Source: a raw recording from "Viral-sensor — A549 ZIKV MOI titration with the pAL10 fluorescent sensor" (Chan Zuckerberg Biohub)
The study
Live A549 human lung adenocarcinoma cells carrying a fluorescent Zika-virus sensor were filmed on a Dragonfly confocal, in one uninfected well and three wells given Zika virus at MOI 0.2, 1 or 5 (16 fields per well). The collection is part of a viral-sensor timelapse effort.

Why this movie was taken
It is one field of the uninfected control well (03), for comparison with the infected wells; no virus was added. Left: sensor fluorescence (GFP readout, white). Right: label-free reconstructed phase, same field, one plane. From general knowledge, not the record, such sensors are anchored in the endoplasmic reticulum and move into the nucleus once cut by the viral protease. 100 frames, 30 min apart, 0 to 49.5 h after the first frame; 0.412 µm per pixel, each panel about 211 µm wide. Fluorescence is a projection that may miss part of the cells' depth, shown at fixed contrast with gamma 0.7; bright parts can saturate. Bleaching, drift and focus are uncorrected. Fields of a well may overlap.

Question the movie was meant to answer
Without virus, where is the sensor signal in the cells, and do its location, its brightness or the cells themselves change over about two days?

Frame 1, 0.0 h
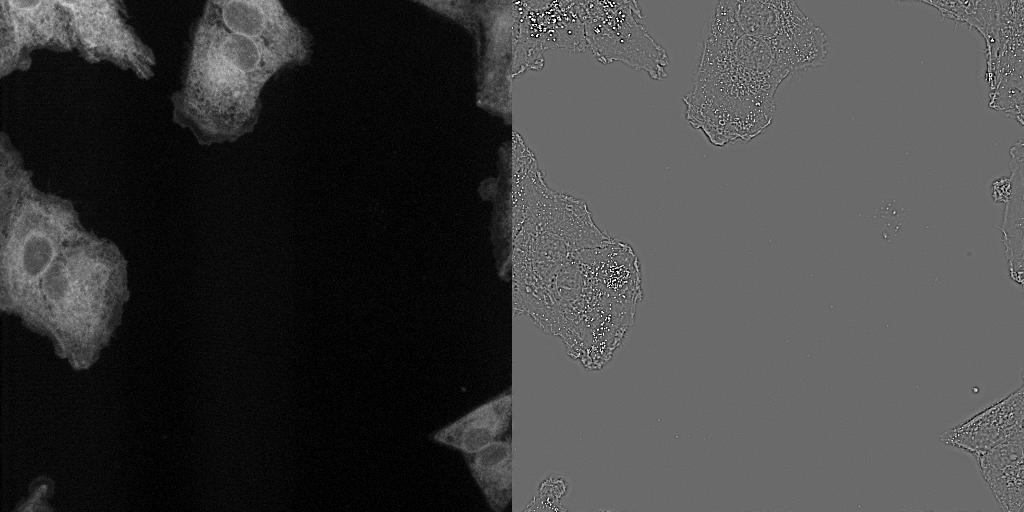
These A549 cells carry a Zika-protease sensor, and with no virus in the well it should stay intact. Such sensors are generally anchored in the endoplasmic reticulum (ER). During infection the viral protease NS2B-NS3 works at that membrane, and cutting the sensor would free its GFP part to enter the nucleus. This control asks whether anything in healthy cells, such as host proteases, division, stress or death, could mimic that shift over two days.

At the start the sensor sits where an ER anchor predicts. It fills the cytoplasm as a fine mesh, densest beside the nucleus, and outlines nuclei with a brighter rim, as expected because the nuclear envelope is continuous with the ER. The nuclei are dimmer than the cytoplasm but not empty; ER above and below them in the projection could account for this, though a little free GFP cannot be excluded. Small dark gaps in the mesh are probably vesicles or lipid droplets that exclude the ER, consistent with the granules in phase.

The cells are sparse, in small spread islands around bare substrate. Thin, ruffled margins with little sensor, clearest on the upper cell group, look like lamellae, where ER is usually scarce. Closely paired nuclei may mean recent division or binucleate cells. There is ample room to migrate and proliferate.

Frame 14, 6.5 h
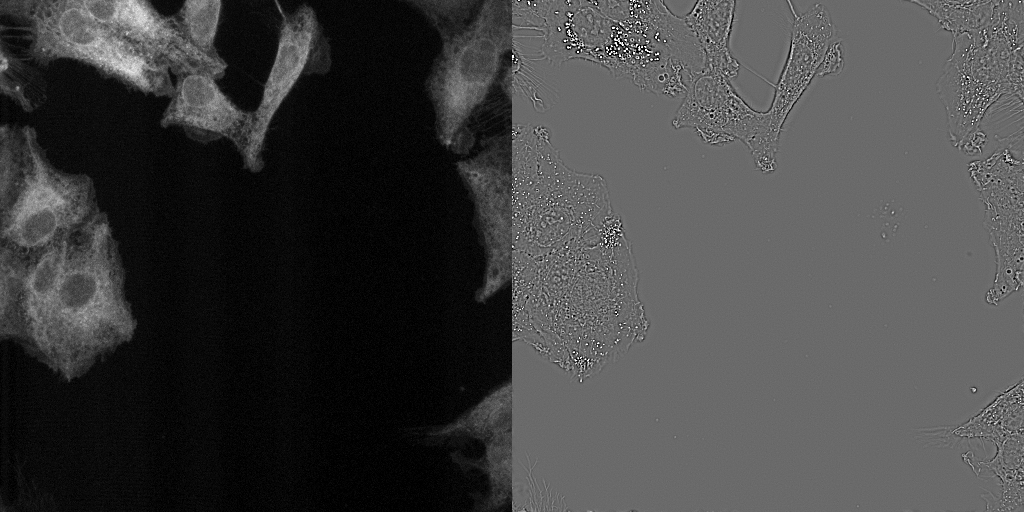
Uninfected cells are dividing and moving, and neither visibly sends the sensor into the nucleus. In the left island, the upper cell draws in its margin by 4.5 h, leaving retraction fibres on the substrate. Bright ER surrounds a dark patch in it, probably condensed chromosomes that exclude membrane. By 5.0 h it is two bodies, and by 5.5 h the daughters have flattened against the undivided lower cell, so the island has three nuclei instead of two. All three are again dimmer than the cytoplasm and rimmed, and stay so at 6.5 h, so the sensor has followed the ER through mitosis.

The upper pair separates by about 2 h, so those were two cells, not one binucleate cell. One rounds up by 4.5 h, has cleaved into two round bodies by 5.0 h and is respreading by 5.5 h, a second division. Its neighbour also draws in over retraction fibres, and thin tethers link the cells nearby.

Retraction fibres also carry faint signal. ER is usually scarce in such thin strands, so some sensor may be at the plasma membrane or free in the cytosol.

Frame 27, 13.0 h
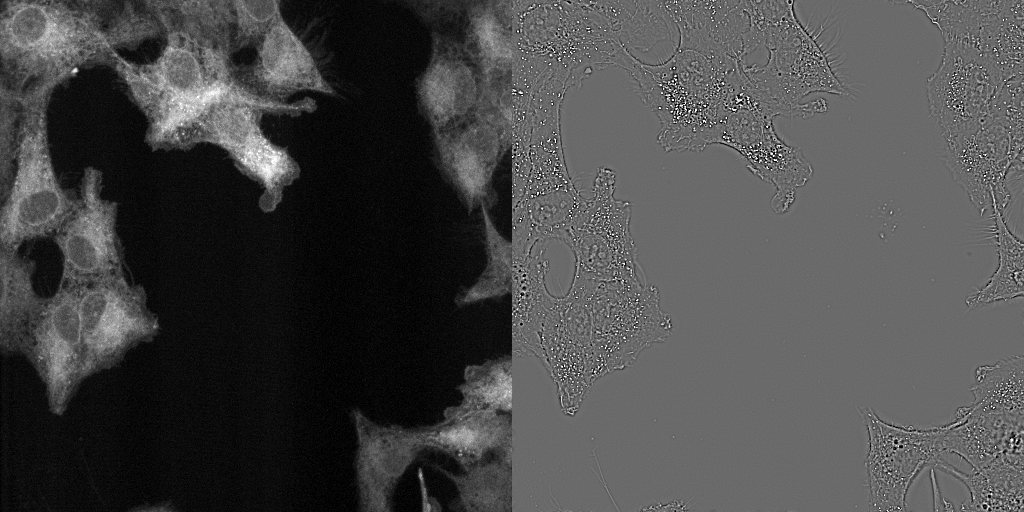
The sensor comes through further divisions with no lasting nuclear signal. In the left island, the cell that had not yet divided draws in at 7.0 h with its nuclear outline lost, and splits into two rounded bodies by 7.5 h, still moored by a fan of retraction fibres. By 8.5 h the daughters have respread and the island has four dim, rimmed nuclei, so the envelope has re-formed from sensor-bearing ER within about an hour. In the right-hand group, another cell is two round bodies in phase at 9.5 h and has flattened again by 10.5 h.

The cells then loosen and crawl. The island's uppermost cell stretches to meet the upper group from about 10 h, while gaps open between its neighbours. Granule-rich upper cells advance onto bare substrate, and bright puncta, visible in them by 8.5 h, become more conspicuous from 10 h, possibly sensor in lysosomes or autofluorescent granules. Their brighter cytoplasm may mostly reflect a thicker, narrower cell body; it lowers nuclear contrast without showing cleavage.

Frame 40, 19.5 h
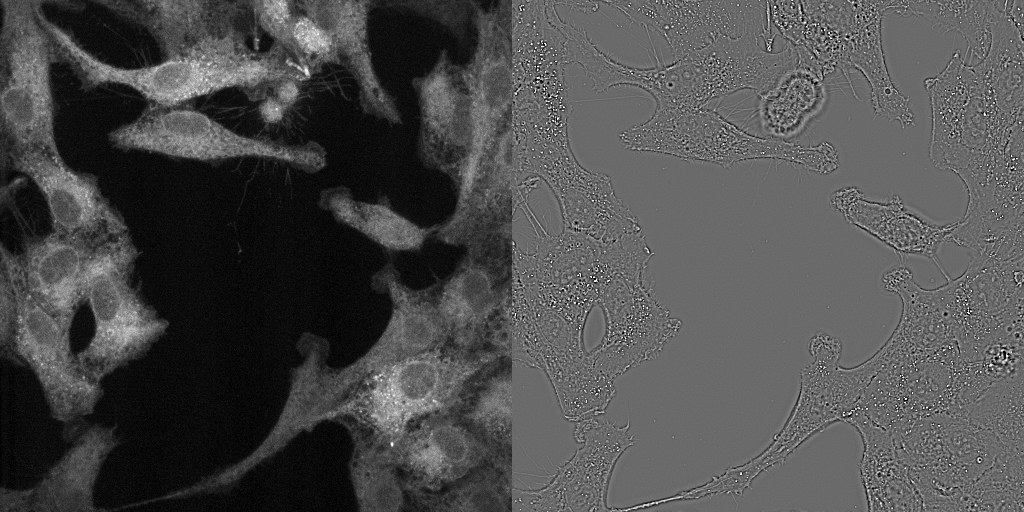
These uninfected cells keep migrating and dividing, and the sensor still behaves as an ER protein: nuclei that lie flat stay dimmer than the cytoplasm and rimmed.

In the upper group, two neighbours divide in succession. The first rounds up by 18.5 h, is two bodies by 19.0 h and has begun to flatten by 19.5 h. The second draws in over retraction fibres at 19.0 h and is cleaved into two lobes in phase by 19.5 h. The sensor shows each pair only as small bodies at first, probably because the projection misses most of a tall cell, so sensor location in rounded cells is uncertain.

An upper cell pulls out a long process by 15.0 h and withdraws it by 15.5 h, leaving branched strands; a shorter one beside it goes by 16.0 h. One strand still carries faint signal at 19.5 h, apparently detached, so a membrane remnant probably retains some sensor or autofluorescent material.

A cell from the right group touches the second dividing cell by 17.5 h, is held by a thin tether at 18.5 h and is free by 19.0 h. Its partner was contracting into mitosis, so rounding may have torn the contact; contact inhibition of locomotion is an alternative. A dim, elongated cell meanwhile crawls in below behind a fan-shaped lamella; its weaker signal probably reflects lower expression.

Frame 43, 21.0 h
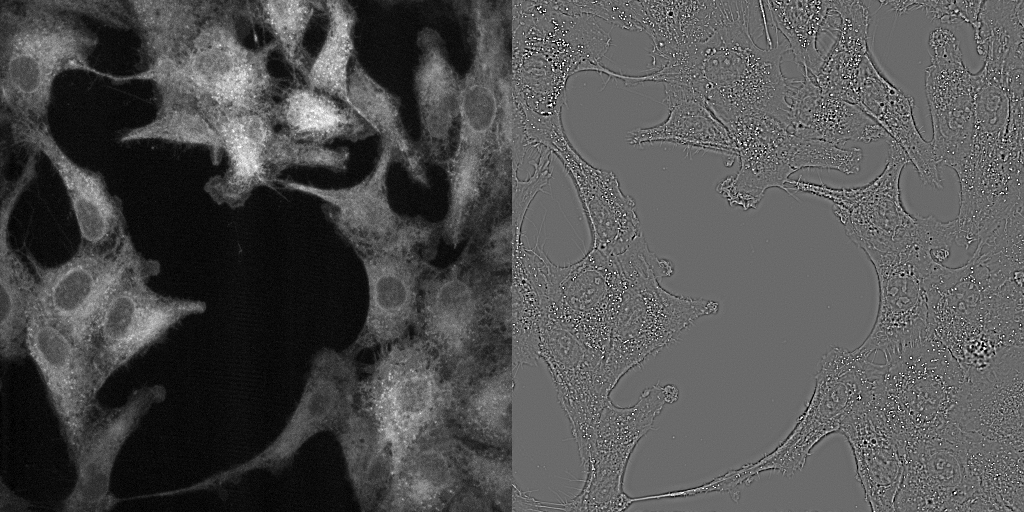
The later of the two upper divisions completes, and the daughters flatten and crawl within about an hour. At 20.0 h one is still round while its sister already spreads over the neighbouring cell; by 20.5 h both have respread. The sensor now fills them brightly, supporting the idea that the small bodies seen earlier were only parts of tall cells. Their brightness probably reflects compact, thick cytoplasm, though retained sensor could contribute. By 21.0 h the lower daughter pushes a ruffled lamella onto bare substrate and appears to have a dim nucleus; the upper one's nucleus is still obscured, so its sensor location stays open.

The right-hand cell that had just come free stretches back, meets the lower daughter near 20.5 h and stays joined by fine threads. This quick return fits a contact torn by its partner's mitotic rounding better than lasting repulsion. The left island also closes its internal gap by 20.5 h.

Elsewhere, flat nuclei remain dim and rimmed, with no sign of sensor release.

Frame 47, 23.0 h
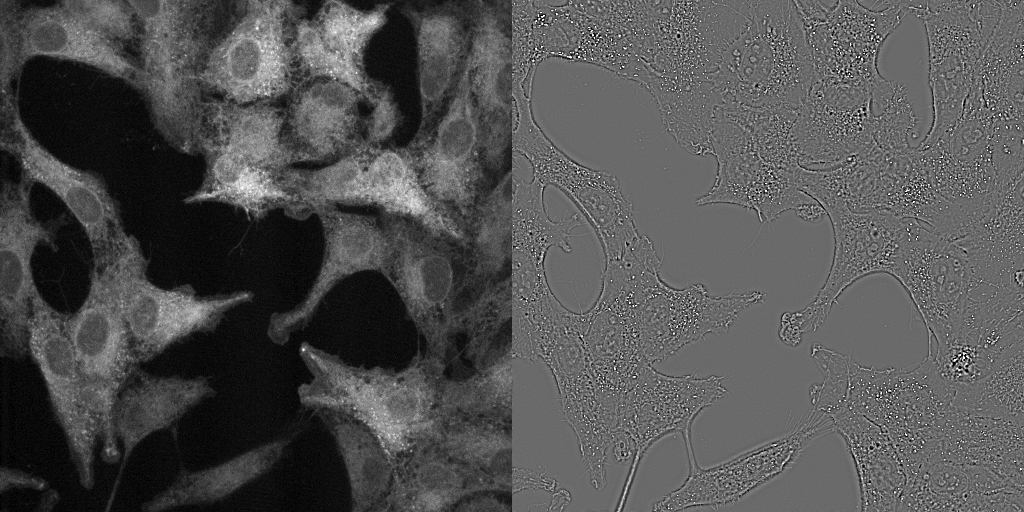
The upper daughter now settles the open question: as it flattens and elongates, a rimmed nucleus emerges from 22.0 h, not bright against the cytoplasm beside it. Its sensor is therefore still mainly in ER, and the earlier brightness probably came from thick, compact cytoplasm. Where cells overlap around the lower daughter, a compact patch looks relatively bright at 22.5 h, but a rimmed nucleus is distinguishable by 23.0 h; stacked cytoplasm is the likelier cause than cleavage.

The lower daughter thrusts a ruffled process into bare space by 21.5 h and withdraws it by 22.0 h, leaving retraction fibres, so this looks like failed adhesion or loss of front dominance. The right-hand cell then pushes out its own process, which keeps lengthening to 23.0 h. The dim cell below moves its body along the long process it had anchored toward the left island, probably by actomyosin contraction. Elsewhere, clearly resolved nuclei stay dim and rimmed.

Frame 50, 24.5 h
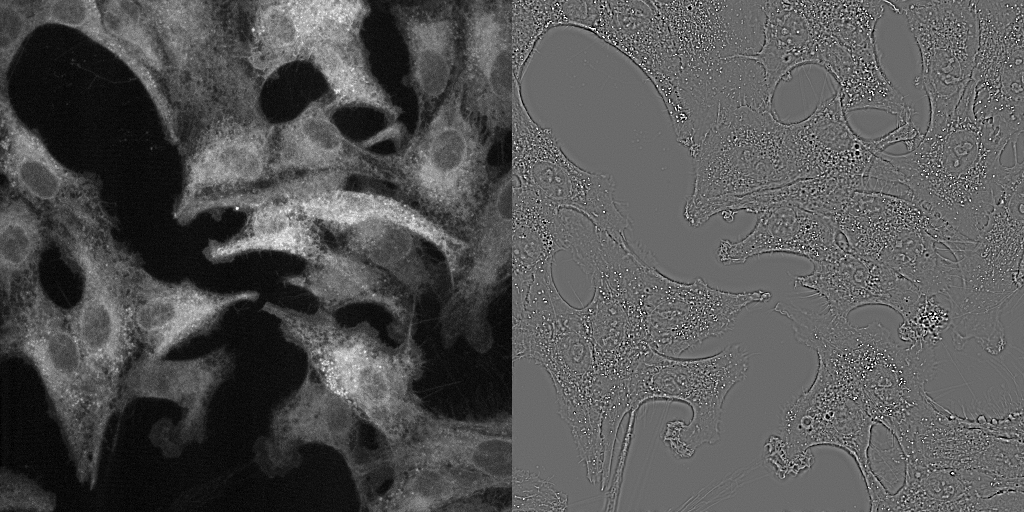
These uninfected cells trade protrusions quickly, and the sensor stays in their cytoplasm. The right-hand cell's long process meets a neighbour below at 23.5 h as a second ruffled lobe sprouts from its side. The cells overlap by 24.0 h. By 24.5 h the process is gone and a short bridge remains, splitting the gap between them. Contact may have suppressed local Rac-driven protrusion, though competition between the two lobes could also explain the withdrawal.

The lower neighbour's tip now almost touches the left island's pointed process. The elongated dim cell crawls out of the field by 24.0 h, leaving faint fibres, while another dim cell beneath the island pushes out a hooked, ruffled process.

Bright puncta become more conspicuous beside the lower neighbour's nucleus, probably lysosomal or autofluorescent, but that nucleus stays dim. The bright cell stretched into an arc hides its nucleus at 24.5 h, so sensor location there is unresolved; other flat nuclei remain dim and rimmed.

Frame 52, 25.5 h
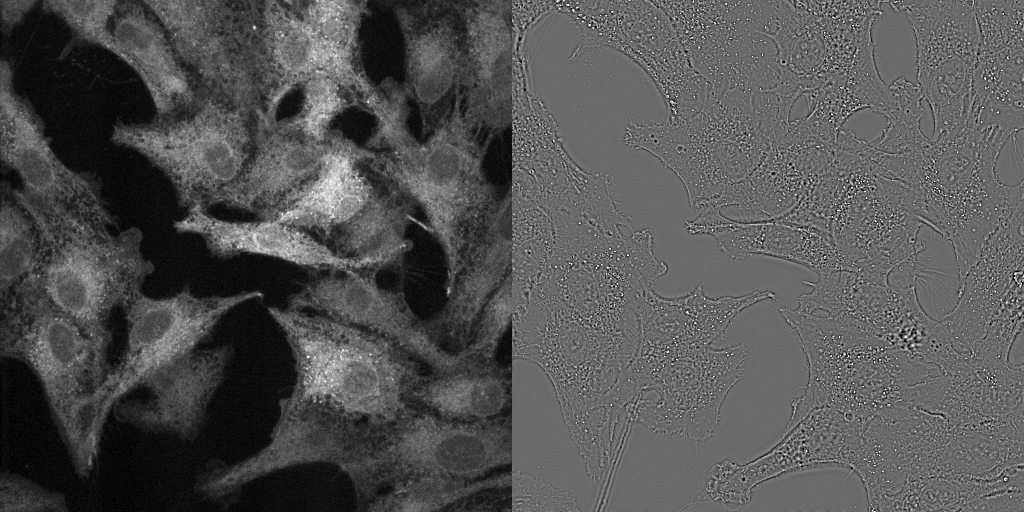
The bright arc-shaped cell recoils, which settles where its sensor is. By 25.0 h it has pulled in to a compact body, leaving bright slivers at its former right end. This looks like rear detachment followed by actomyosin contraction, since the change takes no more than half an hour. Its rimmed nucleus is now visible and no brighter than the surrounding cytoplasm, so the sensor is still mainly in the ER. The bright, thick cytoplasm had hidden it. By 25.5 h the adjoining bright cell has elongated into a spindle, its nucleus also rimmed.

The cell above, whose edge had been stretched taut, pushes a ruffled lobe onto bare substrate at 25.0 h; release of tension from its neighbour may have allowed this. Gaps inside the left island and upper group close or narrow as cells spread into them. The dim cell below the island loses its hook, while a lower cell extends a long, ruffle-tipped process. The two facing tips remain close without clearly merging.

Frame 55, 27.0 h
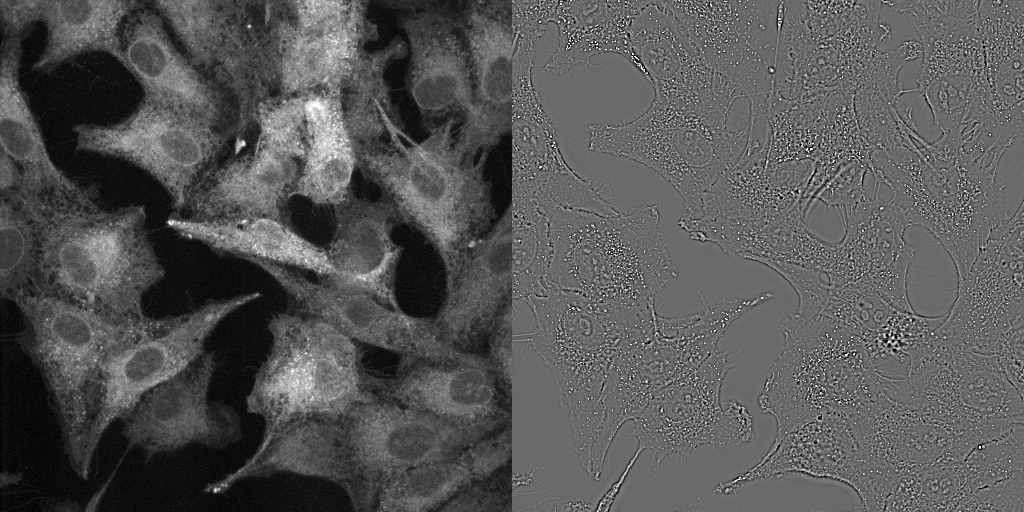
The two bright cells part, and both keep the sensor in the cytoplasm. From 26.0 h the compact one lengthens toward the upper group with its nucleus at the opposite end, the usual rear position in a migrating cell. A gap strung with retraction fibres opens behind it by 27.0 h, so its back has probably peeled off the substrate. The spindle-shaped cell narrows to a bright tip; its nucleus stays rimmed and about as bright as the surrounding cytoplasm. Thick cytoplasm around the nucleus would explain this low contrast better than cleavage.

The two facing tips never join: the lower neighbour withdraws its tip into a blunt edge by 27.0 h, while the island's process thins but holds. A ruffled lobe from the cell between them appears at 26.0 h and is gone by 26.5 h. The lower cell's ruffle-tipped process shrinks to a thin, bright-ended strand, suggesting that its front has collapsed or become a tail. Flat nuclei, including that of the dim cell below the island, remain darker than their cytoplasm.

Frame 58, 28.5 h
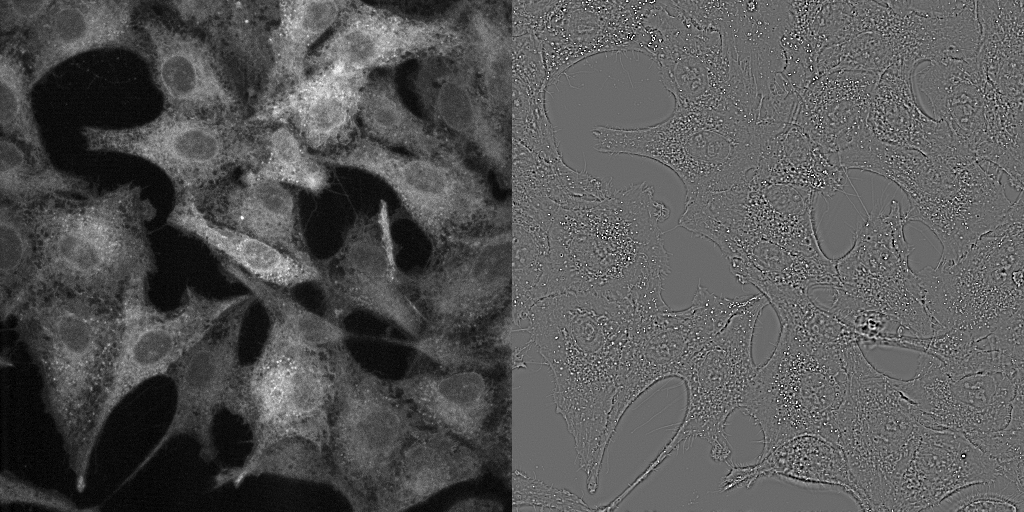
The cells swap partners through a mix of adhesion, contraction and tearing, and the sensor stays in the cytoplasm throughout. The island's thin process holds its position until 27.5 h, then by 28.0 h meets a process from the cell between the facing tips and still touches it at 28.5 h. Its base has broadened, so the contact probably stabilised the protrusion.

The compact bright cell's nucleus moves toward the upper group, leaving its former position at the rear. The spindle-shaped cell draws back its right end; by 28.5 h its rimmed nucleus is darker than the cytoplasm, strengthening the thickness explanation over cleavage. A bright strip remains along the dim neighbour, possibly torn-off tail or that neighbour's folded edge.

The dim cell below the island crawls toward the lower neighbour and contacts it by about 28.0 h, trailing a long tail as a gap opens behind. The lower cell's bright-ended strand spreads again into a ruffled tip, so the collapse I suggested was temporary and it had not become a tail.

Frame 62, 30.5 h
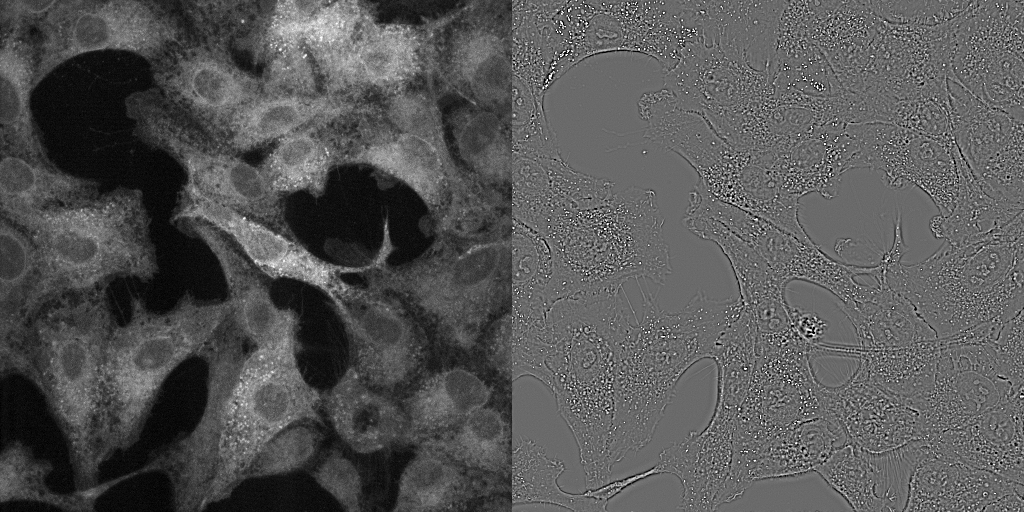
These uninfected cells keep dividing and reshaping without visibly moving the sensor into the nucleus. At the bottom, a thick, partly rounded cell cleaves into two bodies by 29.0 h, which flatten by 30.0 h. The sensor projection captured little of them while tall, so their nuclei remain hard to judge. A neighbour enters mitosis: its nucleus is intact at 30.0 h, but by 30.5 h ER surrounds a dark central patch, probably condensed chromosomes, and its margin has drawn in over retraction fibres.

The bright strip now looks like part of the spindle-shaped cell, not a torn-off tail or the neighbour's fold. As the dim neighbour pulls away, a curved strand joining them emerges by 30.0 h and thins by 30.5 h, probably under tension while its end stays anchored.

The compact bright cell, still rimmed at 29.0 h, climbs into the upper group and thickens, hiding its nucleus from 29.5 h. A smaller puncta-bearing cell beside the bare gap flattens instead, and by 30.5 h shows a rimmed nucleus darker than its brightest cytoplasm, again favouring thickness over cleavage. The upper cell's long process thins and collapses; a broad ruffled lamella occupies that side by 30.5 h, suggesting renewed protrusion there.

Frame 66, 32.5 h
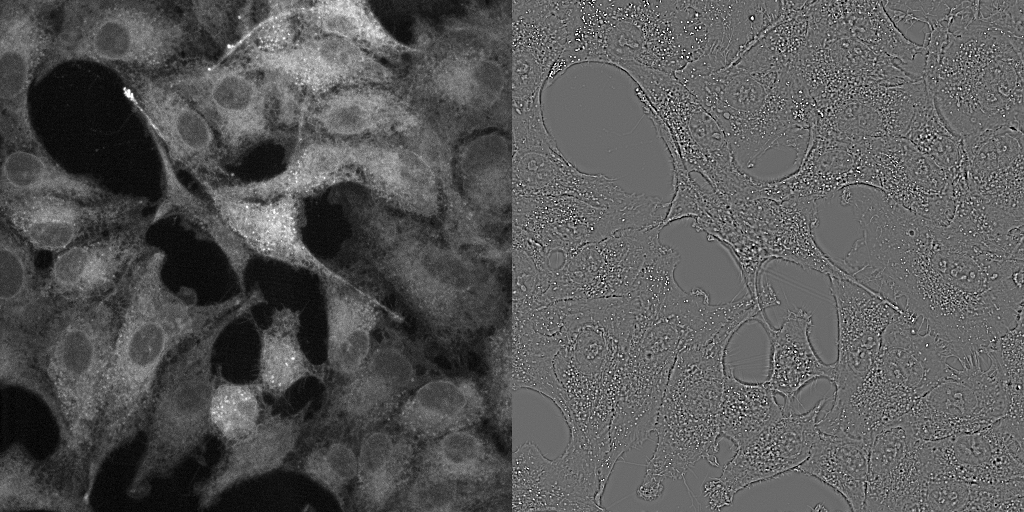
Three uninfected divisions advance here, one with a full test of the sensor. The lower cell caught with a dark patch at 30.5 h is two bodies by 31.0 h. The left island's cell facing the central gap, flat at 30.5 h, rounds up by 31.0 h, its ER encircling a dark, probably chromosomal patch, with a fan of retraction fibres outside. It is two bodies by 31.5 h, and by 32.5 h the flattened daughters have rimmed nuclei darker than their brightest cytoplasm, so the sensor returned to ER and envelope within about an hour.

The puncta-rich cell keeps the same pace: flat with an intact nucleus at 31.5 h, rounded with ER streaks between dark bands at 32.0 h, and two bodies at 32.5 h. A bright cortical bar appears only at 32.0 h, perhaps stacked ER or clustered vesicles. Both compact daughters carry puncta; their nuclei are not yet readable.

The spindle-shaped cell stretches a thin, bright-tipped process along its neighbour to the upper bare area, then shortens and thickens by 32.5 h, hiding a nucleus that was rimmed until 32.0 h. Left-island cells meanwhile bridge the central gap.

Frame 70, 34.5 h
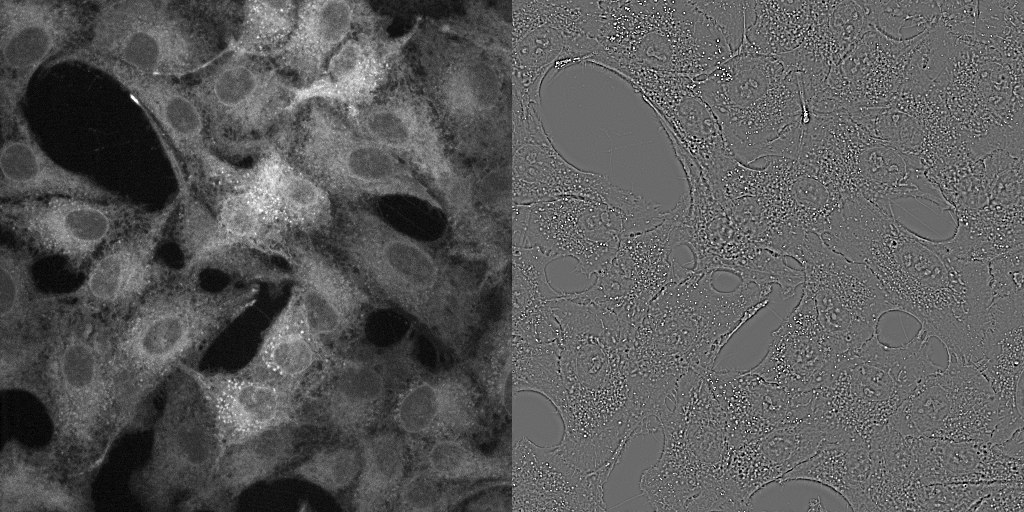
The puncta-rich daughters complete their exit from mitosis with the sensor back in ER and envelope. They spread from 33.0 h, and by 33.5 h, an hour after they were first seen as two bodies, both show rimmed nuclei darker than the surrounding cytoplasm, which persist to 34.5 h. Both keep their bright puncta, which fits lysosomes or granules shared out at division.

The spindle-shaped cell pulls in its long tail by 33.0 h, probably by rear release and contraction. Its nuclear outline then reappears. The neighbouring bright cell's nucleus moves toward it, and by 34.0 h the two bodies abut. At 34.5 h both nuclei are rimmed and the brightest signal lies in cytoplasm between them, favouring thickness or overlap over cleavage.

The island's bridge across the central gap breaks by 33.0 h, leaving a bright tip. Beside it, the dim neighbour thrusts out a ruffled lamella, and spreading cells reduce that space to small holes by 33.5 h. The sheet is still not settled: an oval gap opens on the right by 34.5 h, so cells are still exchanging contacts.

